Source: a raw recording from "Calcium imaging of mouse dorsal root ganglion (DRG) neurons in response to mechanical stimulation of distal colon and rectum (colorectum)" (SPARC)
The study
The authors record from whole DRGs ex vivo, still connected to the colorectum, to characterise how colorectal sensory neurons respond to mechanical and chemical stimuli and where those neurons lie in thoracolumbar and lumbosacral ganglia.

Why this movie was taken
It is one of many recordings across ganglia and mice, not chosen for what it shows. It films the L5 DRG of a female mouse (25.1 weeks, saline group). VGLUT2 sensory neurons express GCaMP6f (brighter when calcium rises); widefield. From the file name, the stimulus is probably graded colorectal distension (steps from 15 to 60 mmHg); onset times are not recorded. Only a small share of a ganglion's neurons serve the colon. Top: fluorescence as deposited, reduced in size. Bottom: same field, aligned, each spot's rise over its baseline relative to its surroundings (black none, white 4%), lightly smoothed; it hides field-wide changes, and focus shifts, movement or debris can light it up. 175 frames, one kept in 12 of 2100, so brief events can be missed; no time stamps (complete recordings in this series last about 30 to 35 s). Scale not recorded.

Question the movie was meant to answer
Do any neurons in this ganglion change their calcium signal during the recording, and if so, which and when?

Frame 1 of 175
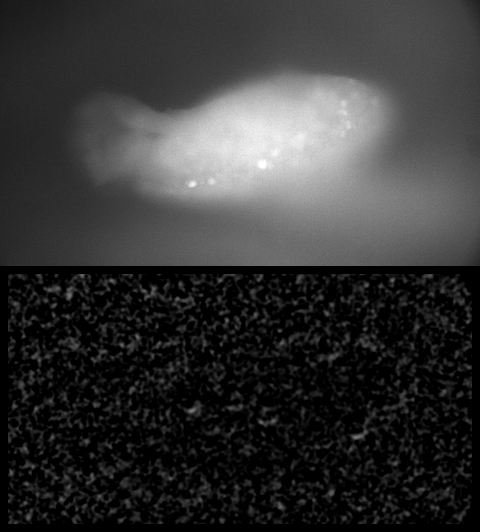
The L5 ganglion holds the cell bodies of sensory neurons whose axons split, one branch running to peripheral tissue and the other to the spinal cord. In a colonic afferent, stretch of the gut wall opens mechanically gated channels at the endings. If the resulting spikes invade the soma, voltage-gated calcium channels open and GCaMP6f brightens within a fraction of a second, then dims as calcium is cleared. Graded distension would probably test which neurons have low or high pressure thresholds. Most L5 neurons serve the hindlimb, and from other work mouse colorectal afferents are concentrated in thoracolumbar and L6–S1 ganglia, so few responders, or none, would be unsurprising here.

The ganglion now appears at rest. Its body glows diffusely, mostly pooled light from out-of-focus neurons, and narrows at one end into what is probably nerve or root. A few somata stand out along one flank and in a cluster near the opposite end. Their brightness alone could mean strong GCaMP expression, sharper focus, or high resting calcium in stressed cells, so it does not show firing. None coincides with a clear rise over baseline: the change map is near noise, and its few faint patches, one outside the ganglion's edge, lack a convincing cell-body shape.

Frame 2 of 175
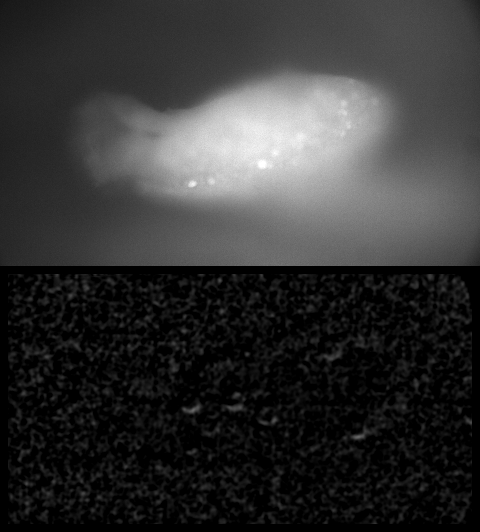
No neuron shows a convincing calcium rise in this interval, so the ganglion still looks at rest. The same few somata along the flank and in the cluster near the far end remain visible without a distinct flare.

The faint patches from the first frame have stayed in place, which makes random noise less likely, but they are thin arcs and streaks. A soma filling with calcium should brighten as a rounded, cell-sized spot, because GCaMP6f fills the cytoplasm. Several arcs curve the same way, one lies outside the ganglion's edge, and a faint one touches the lower side of a bright resting soma. Slight tissue movement or a focus shift probably explains them better than firing, although a weak response in a deep, blurred neuron cannot be excluded. Without a stimulus time, this quiet could be the period before distension or a lack of colonic afferents in view.

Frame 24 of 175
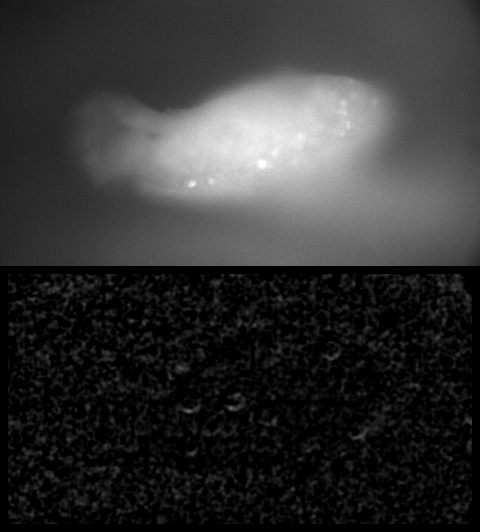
The ganglion's neurons remain at baseline. Across roughly 4 s (if this recording has the usual length), no soma shows the fast rise and slower decay of a GCaMP6f transient. The bright somata along the flank and in the far cluster hold nearly steady, so their brightness probably reflects expression, focus or resting calcium rather than ongoing bursts.

The curved streaks persist in the same places and keep the same orientation, flickering only slightly. A neuron firing a brief burst would fill as a disc and then dim, so this persistence strengthens the movement or focus explanation. The arc below the bright flank soma is again only a rim, as a slight displacement would give.

One faint, rounder patch now appears at the ganglion's margin, near where it narrows. It barely exceeds the noise, has no distinct soma beneath it and was absent just before, so it does not yet count as a response. If distension has begun, no visible neuron has clearly responded.

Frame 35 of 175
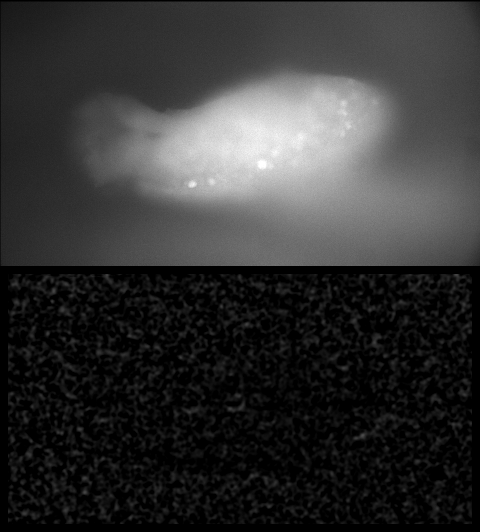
The ganglion begins to move while its neurons stay at baseline for about another 2 s, assuming the usual recording length. The field's edge first slides just after the last note and then holds its new place, so the tissue has been displaced rather than merely jostled. A distending gut could pull on the ganglion through its nerve in this way, so this may mark the first pressure step, though bath flow is not excluded.

No soma fills with calcium as a rounded spot, and the bright cells along the flank and in the far cluster keep their brightness. The faint patch near the narrowing, seen in the last note, appeared just as the movement began and was gone within a few frames, so it was probably part of the shift.

The arcs in the ganglion body, the streak outside it and the rim beneath the bright flank soma all weaken as the tissue moves. Spiking cannot explain a streak where there are no neurons. The tissue is probably sliding past fixed specks in the optics.

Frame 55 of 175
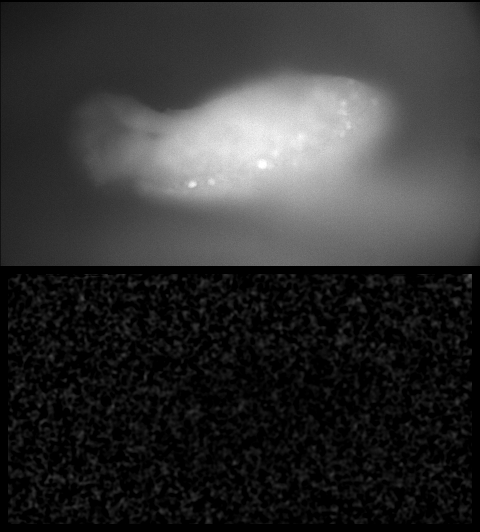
The ganglion's neurons remain quiet for roughly another 4 s, if the recording has the usual length, while the tissue is held displaced, slips partway back for just over a second, and then begins to shift again at the end. No soma brightens and decays as it would after a burst of spikes, and the bright cells along the flank and in the far cluster keep their relative brightness. Intact sensory neurons in a DRG fire little without a stimulus; only about 4% showed spontaneous calcium signals in anaesthetised mice [PMC6625980]. This silence therefore fits healthy cells whose endings are not being driven.

The thin arcs in the ganglion body and beyond its edge stay weak and strengthen slightly when the tissue slips back. They change together, so one shared shift past fixed specks explains them, and none fills out into a soma.

If the displacement reflects a low-pressure step of distension, it has recruited no detectable low-threshold afferent here.

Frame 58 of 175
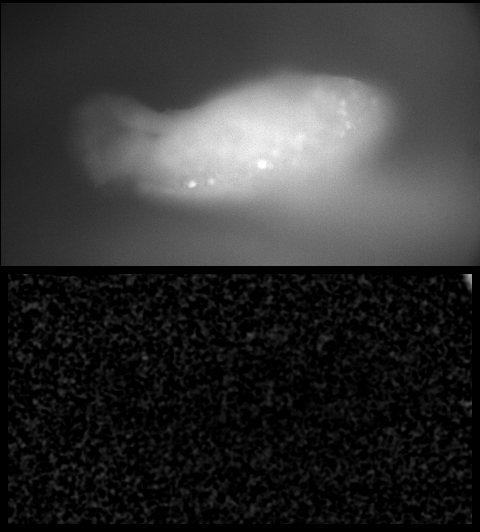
The ganglion is displaced again, further than before, and its neurons stay at baseline through this short interval, about 0.6 s if the recording has the usual length. The bright somata along the flank and in the far cluster keep their relative brightness, and no cell-sized spot holds a rise over baseline from one frame to the next.

The signal that grows is at the extreme corner of the field, well away from the ganglion, so it cannot be a neuron's calcium. It probably arises because the tissue has shifted and alignment slides the field's dark corner out of register. The arcs left from the start of the recording fade out at the same time.

The shift takes only a frame or two and follows a partial return, which looks more like a renewed pull than slow settling. Gut distension could tug on the ganglion through its attached nerve, perhaps as the next pressure step, but bath flow remains possible.

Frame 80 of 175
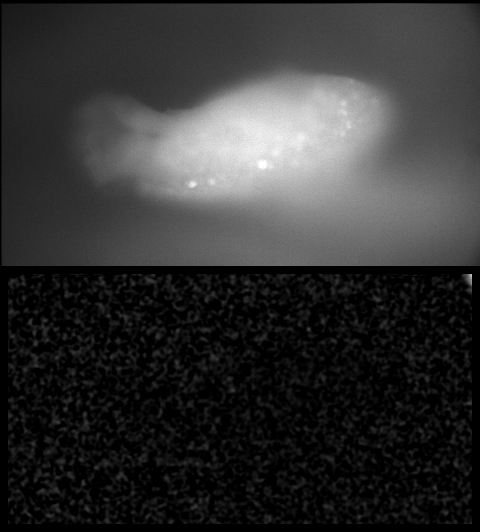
The ganglion stays displaced and its neurons remain silent for roughly another 4 s, if the recording has the usual length, which brings it to nearly halfway. No soma along the flank or in the far cluster rises above the noise. GCaMP6f signals from a burst usually take a second or so to decay, so a strong, sustained discharge should have been caught even with the skipped frames; a single spike or a deep cell could still be missed.

The corner signal outside the ganglion persists, with a speck at the field's edge. Very faint arcs also hold their place in the ganglion body, now curved the opposite way from those at the start. A firing neuron would not turn from one rim to the other, but a fixed speck would look so once the tissue had slid past it.

The pull, if it comes from a distending gut, has now been held for more than 4 s without visibly exciting these cell bodies.

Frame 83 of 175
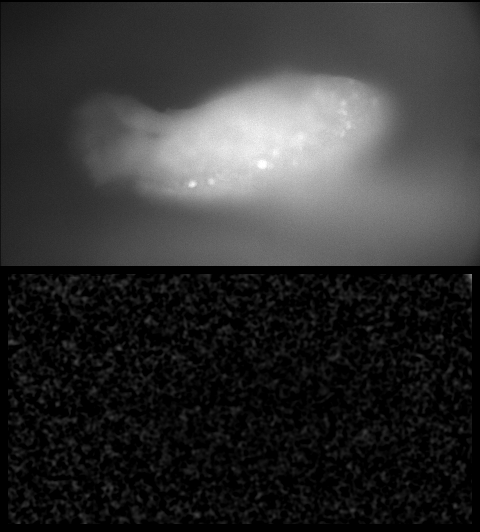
The ganglion slips partway back toward its earlier position at the start of this brief interval, and its neurons remain silent for about 0.6 s, if the recording has the usual length. No soma along the flank or in the far cluster gains a rounded, lasting rise, and the somata keep their brightness and sharpness.

The signal at the corner, outside the ganglion, dims as the edge of the field shifts back within a single frame. The displacement that has just ended lasted about 25 frames, or 4–5 s, close to the length of the earlier one. An earlier protocol for this preparation used 5 s pressure steps [PMC6513768], so the gut being distended and then released now looks a likelier cause than slow drift. The pressure itself is not recorded, so this remains an inference.

If it is right, two probable pressure steps have passed without a detectable response in this view.

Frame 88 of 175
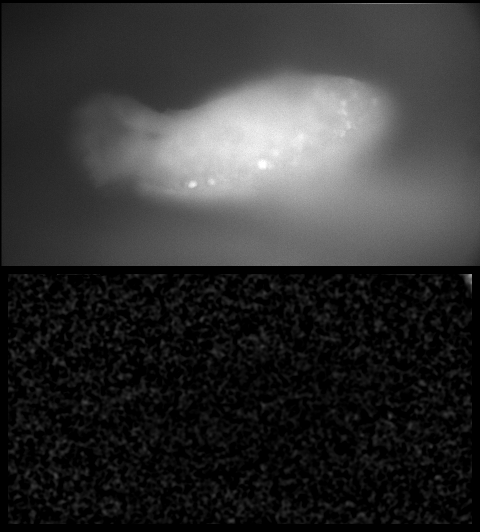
The ganglion's neurons remain silent for about another second, if the recording has the usual length. The bright somata along the flank and in the far cluster keep their brightness, and none gains a rounded rise that lasts from frame to frame. With the recording now at its midpoint, no visible cell has shown a clear calcium transient.

The tissue rests in its partly returned position and is then displaced again at the end, when the signal at the corner beyond the ganglion strengthens and the edge of the field slides while the somata stay in register. The pause lasted about 1.3 s, much like the earlier one. Held displacements separated by short, similar pauses fit repeated steps of gut distension better than random bath flow or vibration, and a third step has probably begun. Faint arcs of the original orientation returned during the pause, as fixed specks would show. The movement has not excited any detectable neuron.

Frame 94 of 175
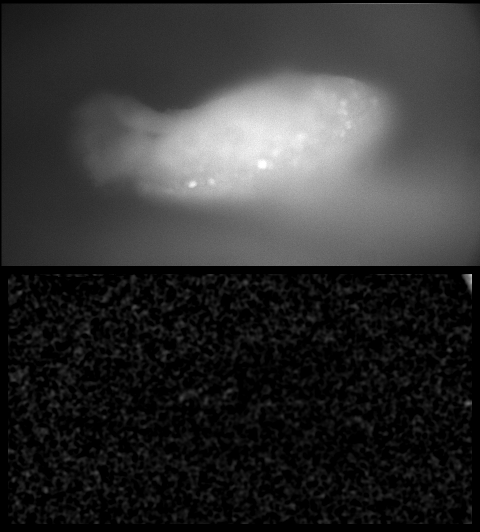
The ganglion is held displaced again, and its neurons still show no convincing calcium transient over roughly another second, if the recording has the usual length. The bright somata along the flank and in the far cluster keep their relative brightness.

Two faint arcs strengthen side by side in the ganglion body, toward the narrowing, and hold their place over the last frames. They are shallow and barely above background, with no distinct soma beneath them, whereas a burst in an in-focus neuron should fill a rounded cell body faster and more strongly. They lie on the upper rims of the same spots whose lower rims lit up at the start of the recording, and they strengthen with the corner signal and the speck at the field's edge, where there are no neurons.

Displaced tissue seen past fixed specks in the optics therefore explains them much better than calcium entry. If this is a third, stronger distension step, it has not recruited a visible neuron at its onset.

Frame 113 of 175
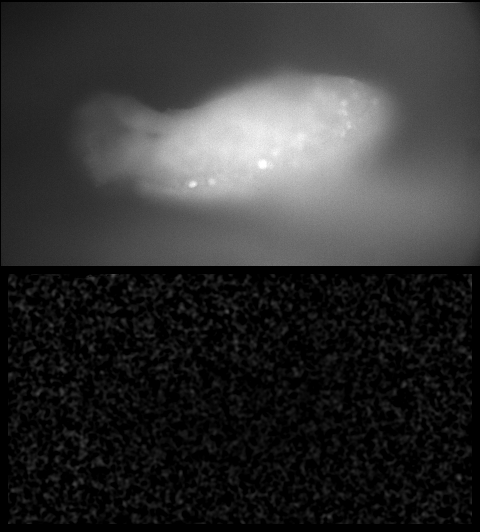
The ganglion's neurons remain silent for roughly another 4 s, if the recording has the usual length, while the tissue stays displaced and then slips back at the end. The bright somata along the flank and in the far cluster keep their relative brightness, and none shows the rise and decay of a calcium transient.

The paired arcs toward the narrowing flicker near the noise level but last for as long as the tissue is displaced. They vanish within about 0.6 s as the edge of the field shifts back, together with the corner signal and the edge speck. Two neurons would have to brighten and dim in step with signals where there are no neurons, so fixed specks in the optics are the far likelier source.

This displacement again lasted about 25 frames, or 4–5 s. If it marks a third distension step, higher pressures have now been reached without recruiting a detectable afferent in this view.

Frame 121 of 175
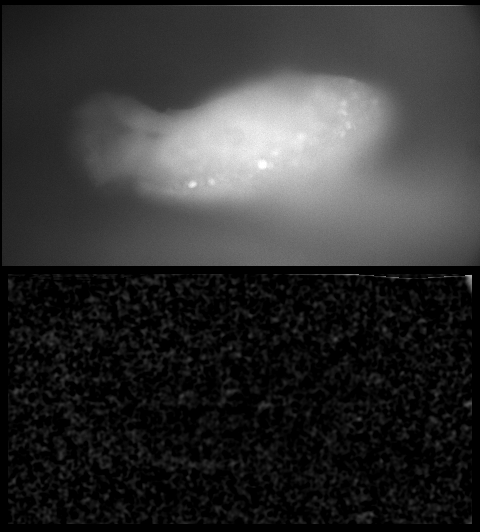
The ganglion's neurons stay at baseline for roughly another 1.5 s, if the recording has the usual length. The somata along the flank and in the far cluster hold their brightness, and no rounded, cell-sized rise persists between frames.

The tissue is still for most of this interval, then shifts abruptly at the end. The corner signal beyond the ganglion returns, and the field's edge slides by more than in any earlier shift while the somata stay in register. With it, a faint, elongated band shows along the ganglion's lower flank, near the bright somata there, with weak arcs in the body. A single active neuron would not brighten as a strip along the margin, so a displaced intensity gradient is likelier than calcium entry.

The quiet stretch was probably another pause between distension steps, and the larger shift fits the start of a stronger one. No neuron fires visibly in the pause or at the new onset.

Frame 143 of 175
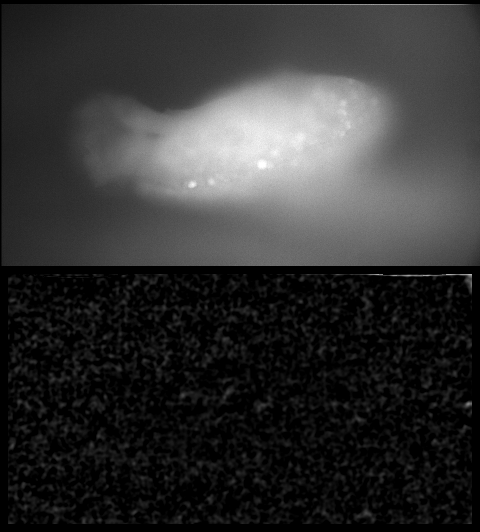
The ganglion stays displaced, by slightly more than before, and its neurons show no convincing calcium rise for roughly another 4 s, if the recording has the usual length. The somata along the flank and in the far cluster keep their relative brightness, and none fills as a rounded spot.

The paired arcs in the ganglion body are back, with others nearby, and flicker in place throughout. Duration alone would not exclude calcium: from other work, slowly adapting colonic afferents can fire for as long as the gut stays stretched. But these arcs remain thin rims with no distinct soma beneath them, and they persist together with the corner signal and a speck at the field's edge, where there are no neurons. Displaced tissue imaged past fixed specks explains all of these better than tonic firing.

The band along the lower flank weakens but stays above its earlier level, which fits the ganglion's displaced edge. If this is the highest pressure step so far, even it has recruited no detectable afferent here.

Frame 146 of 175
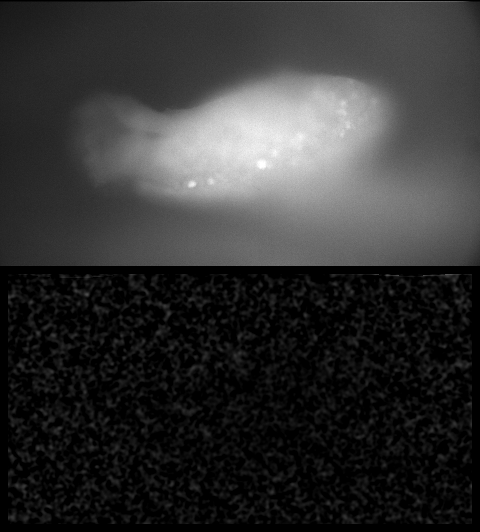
The ganglion slips back toward its earlier position in the last frame of this interval, about 0.6 s long if the recording has the usual length, and its neurons remain without a clear calcium transient. The somata along the flank and in the far cluster keep their relative brightness, and none brightens as a rounded spot.

The arcs in the ganglion body weaken and vanish as the corner signal and the edge speck fade and the edge of the field slides back abruptly. Neurons ending a discharge could dim this fast, but calcium clearance would not also remove signals where there are no neurons. The displacement had lasted about 25 frames, like the two before it, so this is probably the release of a fourth distension step.

A faint, diffuse patch near the ganglion's upper margin lingers, barely above noise and with no distinct soma beneath it. It lies along the edge of the ganglion and is probably residual movement, although weak activity in a deep cell cannot be excluded.

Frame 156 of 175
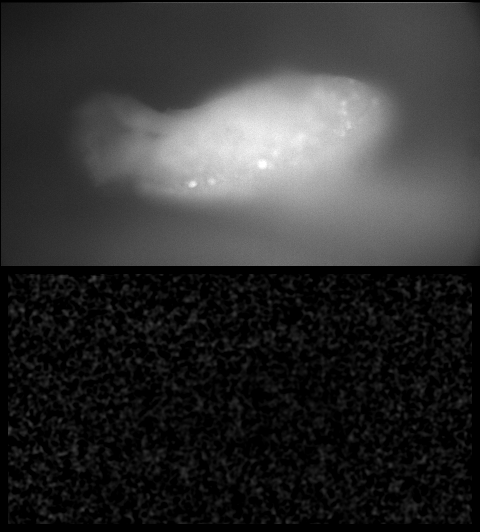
The ganglion's neurons stay at baseline for roughly another 2 s, if the recording has the usual length. The tissue jitters slightly at first and then settles near, but not quite at, its starting position. No soma gains a rounded rise that lasts between frames, and the change map is close to plain noise both inside the ganglion and beyond it. The somata in the far cluster keep their brightness and sharpness.

The faint patch near the upper margin did not persist as a spot, so it was probably residual movement rather than a deep cell responding. The paired upper arcs and the corner signal have not returned, which keeps them tied to the displaced tissue. In their place, very faint arcs of the original orientation reappear, as expected for fixed specks once the tissue moves back.

If the gut has just been released from its last step, no neuron shows a visible off-response or lingering discharge. With little motion here, a strong response in a sharply focused neuron should have been visible.

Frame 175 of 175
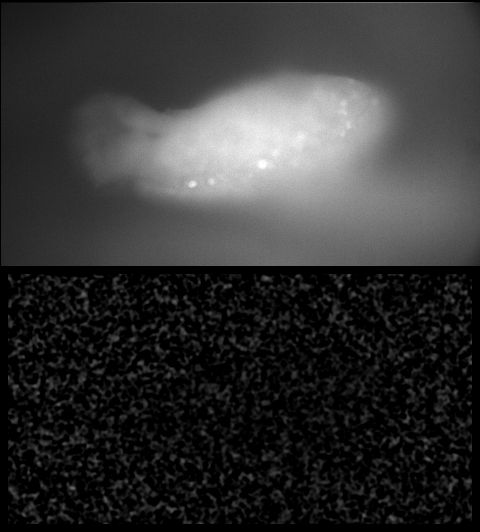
The ganglion's neurons end the recording with no clear calcium transient in roughly the last 3–4 s, if it has the usual length, and the tissue no longer moves. The somata along the flank and in the far cluster keep their relative brightness. One faint, rounded, cell-sized spot rises at the lower margin, toward the narrowing, by a little under 1% for about a second, then dims. It lies at the ganglion's edge, with no distinct soma beneath it, near the limit of what can be detected. It could be a weak transient in a blurred neuron, drifting debris or an edge effect, and does not count as a response. The stronger flicker at the very end covers ganglion and background alike, so it is noise.

Over the whole movie, no neuron gave a convincing response. Four held displacements, each about 4–5 s, suggest that the gut was distended, so the simplest explanation is that few or no colonic afferents had detectable somata in this view. In earlier work only 0.9% of colorectal afferents lay in L5 [PMC6513768]. Deep cells, single spikes and brief transients could still have been missed.

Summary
DRG neurons carry signals from peripheral tissue to the spinal cord. In colonic afferents, stretch opens mechanically gated channels at endings in the gut wall. Spikes that invade the soma admit calcium, and GCaMP6f brightens and then dims.

In this L5 ganglion, no neuron did so convincingly. The bright somata along the flank and in the far cluster kept nearly constant relative brightness from frame 1 to 175, about 30–35 s if the recording has the usual length. What did change was the ganglion's position. It was displaced four times, from about frames 25 to 47, 56 to 80, 88 to 112 and 121 to 145, each for roughly 4–5 s, with pauses of 1–2 s and generally larger shifts later. Another recording labelled L5 from this mouse, apparently the same ganglion, repeats almost the same timing. An L6 ganglion from another mouse shows a similar series of four. An earlier protocol for this preparation used four 5 s steps of 15 to 60 mmHg [PMC6513768], so these shifts probably mark graded distension tugging on the nerve. The thin arcs lit one rim at the start and the opposite rim during the larger shifts, and lie at the same places in the other L5 recording, so they are fixed specks in the optics, not cells.

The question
No neuron showed a convincing calcium change, so I can name no responder. One rounded, cell-sized spot at the lower margin rose by a little under 1% for about a second around frames 168–174, more than 3 s after the last displacement; it is too weak to count. A rounded rise of about 2% in a sharply focused cell away from bright edges should have been visible in the steady stretches. Clear responders in the L6 recording rise by 6–24%. The brightest flank soma is clipped in the fluorescence view, so its steadiness rests on the change map. Single spikes, deep cells and transients between kept frames could be missed, and field-wide changes are hidden there. Absent distension now looks unlikely, but pressure was not recorded. The silence fits an earlier survey in which only 7 of 791 colorectal afferents lay in L5, all with high thresholds [PMC6513768].

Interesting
1. The ganglion's movement may serve as a stimulus record. The four repeated steps are clear; that they follow colonic pressure is a strong inference. Recording pressure together with tissue position would test it and could date responses across the series.

2. The ganglion is displaced by up to about half a cell body while its neurons stay silent, so this small pull on the nerve probably does not itself excite these somata. Confidence is moderate, because sparse spikes could escape detection. Moving the nerve without distending the gut would test it.

3. A few somata stay much brighter than their neighbours without transients. They could express more GCaMP6f, lie in better focus, or hold high resting calcium after injury. Depolarising with potassium, adding a dead-cell dye and refocusing through the depth would separate these, and would show whether these cells can respond.

